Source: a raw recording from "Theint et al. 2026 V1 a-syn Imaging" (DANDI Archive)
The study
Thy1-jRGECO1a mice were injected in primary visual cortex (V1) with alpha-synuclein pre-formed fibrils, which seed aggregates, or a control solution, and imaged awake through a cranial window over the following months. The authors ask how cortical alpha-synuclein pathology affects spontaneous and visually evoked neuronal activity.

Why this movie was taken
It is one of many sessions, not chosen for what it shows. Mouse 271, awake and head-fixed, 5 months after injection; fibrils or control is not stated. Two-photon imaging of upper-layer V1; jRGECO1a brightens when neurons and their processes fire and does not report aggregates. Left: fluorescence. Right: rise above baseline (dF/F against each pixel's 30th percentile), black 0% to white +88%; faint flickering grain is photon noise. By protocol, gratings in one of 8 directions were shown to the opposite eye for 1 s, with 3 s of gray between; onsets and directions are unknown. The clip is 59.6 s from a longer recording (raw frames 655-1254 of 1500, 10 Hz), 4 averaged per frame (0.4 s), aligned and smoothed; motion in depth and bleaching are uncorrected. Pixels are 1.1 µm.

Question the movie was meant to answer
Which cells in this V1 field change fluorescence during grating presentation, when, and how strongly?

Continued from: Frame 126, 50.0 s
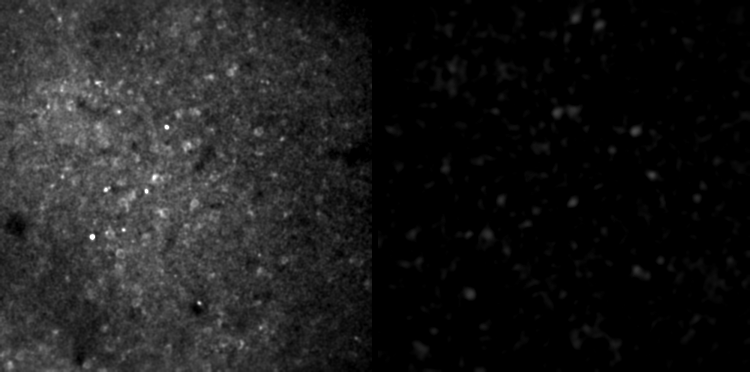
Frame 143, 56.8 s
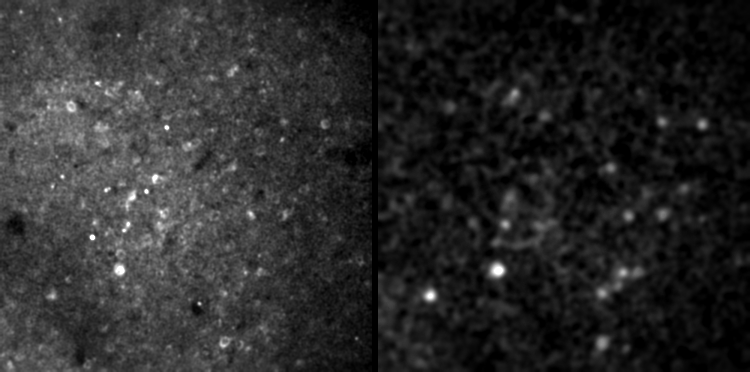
The excitatory network stays in its lull for about 3 s, then recovers in steps, with single cells firing before the wider signal rises. Even in the lull one soma in the lower half flares at 50.4 s. At 51.2 s almost nothing is raised though rings and inert compact spots remain as before, so activity itself is low. An upper-left and a central soma stand out at 52.4 s, and another upper-left cell reaches the top of the dF/F scale at 52.8 s. Only then, at 53.6-54.0 s, does neuropil rise, so strong somatic bursts precede the diffuse activity of dendrites and axons here.

Upper-left cells lead at 54.4 s. During a brief neuropil dip at 54.8 s the lower cell of the touching lower-left pair is already strong; it stays raised, exceeding the scale at 56.8 s, while its upper neighbour stays near baseline. It therefore probably fired for about 2 s, and does not always recruit that neighbour. A lower-left soma also reaches the top at 56.8 s, and about twenty others stand out, including a lower-edge ring, suggesting shared input.

The lull near 50.8 s and the dip at 54.8 s are again 4 s apart, close to the stimulus cycle, even though this recovery skips a broad co-activation.

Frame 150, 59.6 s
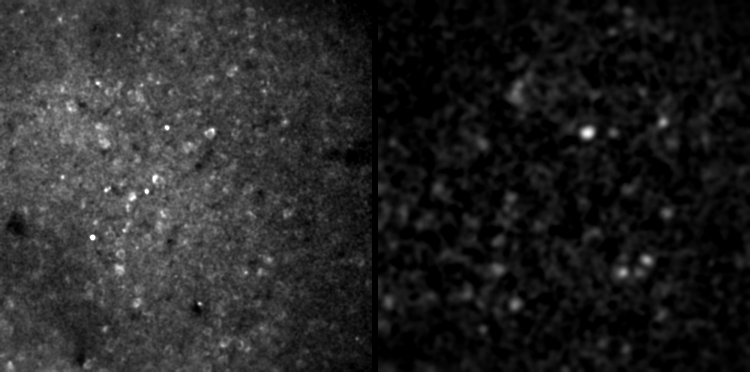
The excitatory network passes its co-activation to an upper and central set, then quiets and re-engages some earlier cells. By 57.2 s the lower cell of the touching pair and the lower-left soma have fallen to about a third or less of their peaks. At 57.6 s a central-cluster cell exceeds the scale, with two upper somata strong and neuropil raised; the central cell and one upper soma hold at 58.0 s, while compact spots beside them are unchanged, which favours a real burst. By 58.4 s these have mostly faded, and neuropil is lowest in the upper field, as at 46.8 s.

The touching pair's lower cell reaches baseline at 58.0 s, then rises again and stays strong through 59.2 s. By 58.8 s the lower-edge ring and two right-side cells from 56.8 s also return. This could be one ensemble reactivating. Inert spots dim slightly, by under a tenth, at 57.2 s and 58.4-58.8 s, so a small focus change is possible; but the cell is bright at 58.8 s despite it and dark at 58.0 s without it, so focus does not explain its return.

At 59.6 s it has halved, and a different upper-central soma jumps to near the top of the scale. Across the clip, firing is sparse and rotating within a network paced close to the 4 s stimulus cycle; without onsets, a cell's grating direction cannot be assigned.

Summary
Excitatory neurons in upper-layer V1 fire brief bursts. Calcium entering with each burst brightens jRGECO1a, then clearance dims it. In this awake mouse, firing was sparse and rotated among scattered cells: an upper-left soma led at 0.0 s, a different set including a right-edge cell at 15.2 s, an upper-edge cell at 30.0 s and an upper-central soma at 59.6 s. Most strong somatic rises faded within about 1 s, as expected for a sensor whose signal halves in 110-180 ms in V1 of these mice (PMC6181368). Others fired repeatedly, such as a central soma from 11.6 to 14.0 s.

Broader co-activations, often about twenty somata above raised neuropil, came near 9.2, 15.6, 24.8, 28.4, 32.0, 35.2, 39.2, 48.0 and 56.8-57.6 s, suggesting shared input. Neuropil lulls fell near 10.4, 14.4, 18.4, 23, 26.4, 30.4, 34.4, 38, 42, 46.4, 50.8 and 54.8 s. The diffuse swings scaled with local sensor brightness, while inert compact spots did not change with them. They are therefore mainly real neuropil activity, not motion in depth, brightness drift or leaked display light.

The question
The movie shows which cells change, when and roughly how strongly, and that the network follows the stimulus cycle, but not which grating drove which cell. A 4 s rhythm is present in neuropil here and in grating recordings from two other mice, but not in two spontaneous recordings from this mouse. About half of 81 clearly active cells carried it above their local neuropil, against a quarter of quiet patches here and 11-14% of active cells in the spontaneous recordings. Their preferred times fell mainly into two windows roughly 2 s apart, so cells probably respond to different parts of the cycle. Many events fall outside any fixed phase, so spontaneous firing continues. About 40 cells rose above roughly +70%. Averaged over the soma, an upper-edge cell reached about +165% at 18.8 s and an upper-right cell +142% at 44.8 s; the touching lower-left pair at 35.2 s exceeded +100%, but saturated. Onsets and directions are needed to call any rise a tuned grating response. The movie cannot reveal treatment or pathology effects.

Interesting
First, neuropil lulls recurred about every 4 s from 10.4 to 54.8 s, and single cells joined the rhythm. A soma below centre peaked strongly at 3.2, 31.6, 38.8, 43.6 and 47.6 s, near one phase of the cycle. Stimulus-locked drive is the likely cause. Neuropil in mouse V1 is known to respond to gratings more reliably than single somata (PMC5519560). Confidence is high for the rhythm, moderate for grating drive and low for which phase is the grating. Align the full recording to stimulus onsets, and record locomotion.

Second, the touching lower-left pair fired together at 35.2 s, the lower cell leading, but from 54.8 to 56.8 s that cell was active while its neighbour stayed near baseline, and at 48.4 s the upper cell was the stronger. They may share input only sometimes. Confidence is fairly high that the activity differs, low on cause. Image the pair faster, compare tuning and test connectivity by paired recording.

Third, the intense compact spots remained steady. jRGECO1a is known to accumulate in lysosomes in Thy1-jRGECO1a mice (PMC6181368), so lysosomal sensor is likely, with lipofuscin an alternative. Confidence is high that they are mostly inert, moderate on identity. Test with spectral imaging, LAMP1 staining and matched control mice.

